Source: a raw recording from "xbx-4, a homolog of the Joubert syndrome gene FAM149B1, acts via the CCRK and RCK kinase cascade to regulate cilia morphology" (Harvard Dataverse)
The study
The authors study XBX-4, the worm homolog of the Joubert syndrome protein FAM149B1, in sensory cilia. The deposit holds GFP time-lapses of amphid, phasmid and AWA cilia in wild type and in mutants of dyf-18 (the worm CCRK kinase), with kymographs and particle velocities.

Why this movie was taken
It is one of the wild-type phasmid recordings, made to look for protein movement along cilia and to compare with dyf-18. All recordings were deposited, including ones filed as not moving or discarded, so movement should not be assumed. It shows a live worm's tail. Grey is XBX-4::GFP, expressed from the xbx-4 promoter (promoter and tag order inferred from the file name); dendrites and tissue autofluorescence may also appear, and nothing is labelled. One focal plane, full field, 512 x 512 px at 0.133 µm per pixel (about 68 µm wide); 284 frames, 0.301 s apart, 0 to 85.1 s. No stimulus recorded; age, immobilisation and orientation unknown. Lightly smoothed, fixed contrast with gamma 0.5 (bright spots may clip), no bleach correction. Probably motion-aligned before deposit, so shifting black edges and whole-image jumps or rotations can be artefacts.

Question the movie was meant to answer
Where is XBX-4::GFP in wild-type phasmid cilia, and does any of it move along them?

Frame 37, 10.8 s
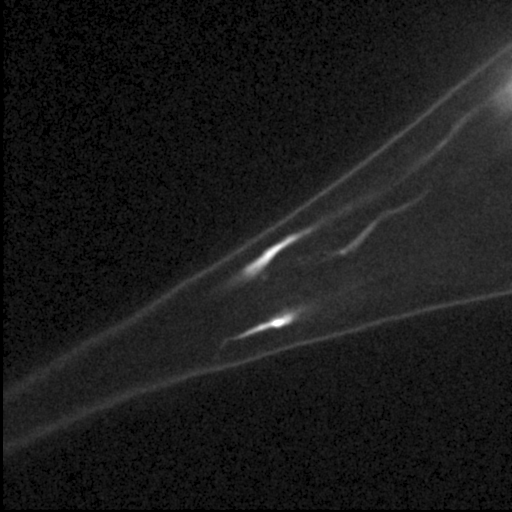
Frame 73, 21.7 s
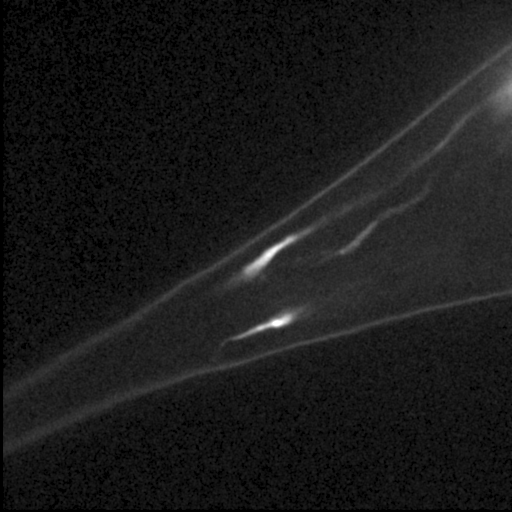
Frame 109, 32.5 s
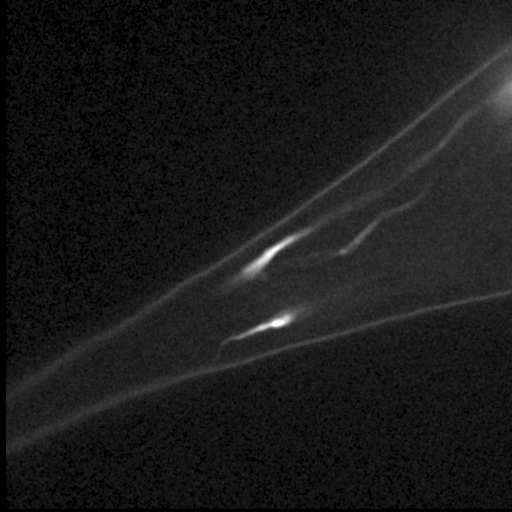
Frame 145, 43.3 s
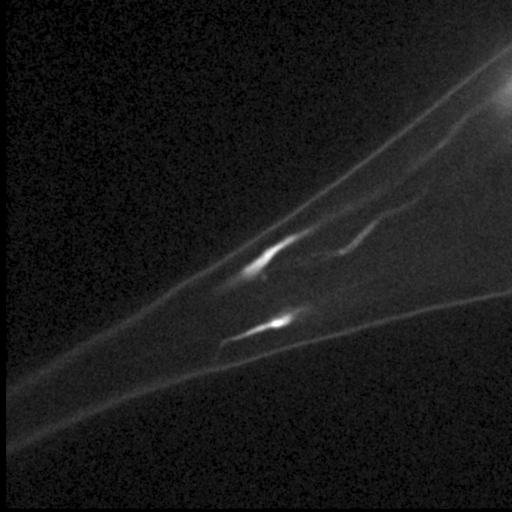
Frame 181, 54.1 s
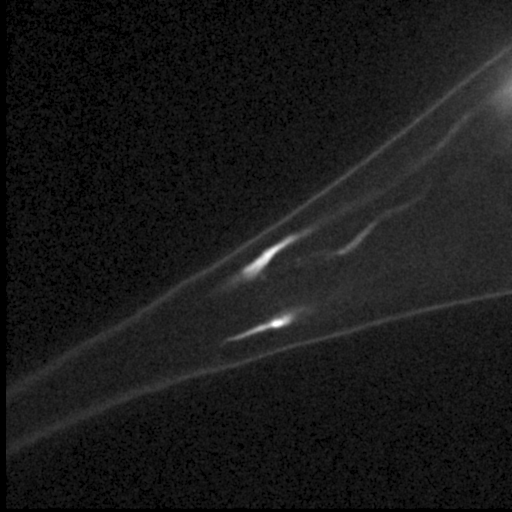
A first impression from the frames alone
XBX-4::GFP moves only tipward and gains speed outward, but does not reach the speed expected of OSM-3 alone. In the frame-by-frame measurements in the notes, small fluctuations of a few percent advance at about 0.4 µm/s near the base and 0.6 to 0.7 µm/s farther out, with no return movement. The contact sheets are too coarse to show this and show only the stable pattern. In other work on worm cilia, kinesin-II is slower and OSM-3 alone, in the distal segment, is clearly faster (roughly 1 µm/s or more). XBX-4 may therefore ride mainly on trains driven by kinesin-II or both motors, and leave before OSM-3 takes over fully. It could then return by diffusion or in carriers too dim to see. The alternative is that the fastest, most distal stretch is too dim to measure, or that an inclined cilium makes the projected speed too low.

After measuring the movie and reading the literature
XBX-4 moves outward at ordinary ciliary transport speeds
In one worm sensory cilium a Joubert-syndrome-related protein tagged with GFP drifts outward at about the speed of the standard cilium transport trains; whether it also comes back, and whether it stays slower than the fastest motor, the recording cannot show, and one of three sister recordings hints that it does come back.

Several needed tests could not be run: no motor or IFT marker, no bleaching, no depth correction, and no significance test of the gradient in the sister movie. The paper could not be opened.

The tail recording shows XBX-4::GFP filling a phasmid ending from a bright base through a tapering shaft to a thin bent tip. The first reader said faint fluctuations move only outward, speed up, and never reach the speed of the kinesin OSM-3 alone.

Outward movement is real in the mid shaft of one of this movie's two endings. I compared neighbouring points with time running forward and backward, which cancels flicker. The signal moves tipward at 0.70-0.75 um/s whatever mask, background or registration is used; simulated trains were recovered well, and paths beside the cilium gave much smaller values. It is patchy: nothing at 4.0-5.6 um or at the bend, and negative beyond 9.4 um.

The rest is not established. The slow base depends on registration. The gradient is not significant. Distal estimates of 0.8-1.0 um/s, up to 1.2, overlap OSM-3. My measure is outward minus inward; it excludes a mid-shaft return of about 20% of fluctuation variance, not a weaker one.

Clear outward flow repeats in one of three wild-type sister movies, weakly in another. In that one, Phasmid-wt_197, peak speed rises from 0.3 to about 1.0 um/s and the outer part has net baseward flow near 1.2 um/s, robust to masks. Against it: two cilia overlap, its speed shifts with the mask, an off-cilium path gave a smaller baseward value, and across all 46 bins baseward and tipward extremes are about equally common. It hints at return but does not prove it.

Could processing produce this? Smoothing and contrast treat both directions alike (inference). Alignment could distort the base speed; shifts reach 1.55 px. Single-plane projection can only lower speeds. Averaging over time cannot show single trains.

Ordinary intraflagellar transport is the plain explanation: dynein subunits move outward at 0.75-0.79 um/s in the middle segment, 0.55 with kinesin-II alone, 1.18 with OSM-3 alone, and accelerating trains are known in phasmids. The two-motor part of the first reader's idea fits; early departure and diffusive return are untested. Motor identity is inferred from speed. The record says the authors measured these velocities, so little is new.

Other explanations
1. First reader: XBX-4 leaves before OSM-3 takes over, returning by diffusion. About 0.1. For: no net return in the main movie; no signal at the bend and negative S beyond 9.4 um. Against: 0.8-1.0 um/s signal at 8.4-10.6 um and wt_197 return. Its two-motor part agrees with the mid-shaft speed and is kept.
2. Outward on trains, return too sparse or dim to see. About 0.3; fits the main movie fully. Against: wt_197 only.
3. Motion, alignment or focus artefact. About 0.07 for the mid shaft: it survives no registration and three masks, and off-cilium S is much smaller. Live for the base (registration-dependent) and for baseward bins in jumpy movies.
4. Slope in depth makes projected speed too low. Untested in one plane; it would weaken the 'too slow' claim.
5. Diffusion alone: gives no directional asymmetry (inference).
Rivals 1, 2 and the best explanation overlap, so the numbers need not sum to 1.

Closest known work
Nearest opened: PMC3112216: IFT-dynein subunits in worm cilia, wild-type middle 0.75-0.79 and distal 1.19-1.30 um/s anterograde, 1.1-1.35 retrograde. Same: mid-shaft speed and two-motor logic. Differs: other protein, tracked particles. Left as new: only a correlation-based XBX-4 speed for one cilium, perhaps already in the deposit's velocity data.
PMC11043347 (opened): phasmid single molecules; kinesin-II rises from about 0.1 to 0.35 um/s in the transition zone, then a handover zone.
PMC5331336 (opened): dynein trains, retrograde about 1.7 um/s; bent phasmid tip commonly out of focus.
PMC9391949 (opened): XBX-4 regulates DYF-18; no XBX-4 movement in the passages read.
PMC13126320 (opened): xbx-4 behaviour; no transport in the passages read.
PMC3555793 (abstract only): DYF-5 and relatives regulate IFT.
PMC8692433: source, could not be opened.

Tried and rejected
Fourier-split kymographs and variance ratios on the whole path were dominated by whole-cilium flicker. Slant stacks and single-distance peak lags gave noisy speeds, with no net signal near 4.6 and 8.6 um and net baseward near 10.6 um. Tip-local registration changed nothing. The main movie's upper ending: no tipward bin reached z 3, and one baseward bin did (-3.0); other baseward bins at or below -3 were in wt_197 lower and upper, wt_220, dyf-18_174 and dyf-18_182. The wt_220 bins include its jump; only its first 23 s were viewed as kymographs. dyf-18 speeds were not compared with wild type: short, crossing endings and mixed signals.

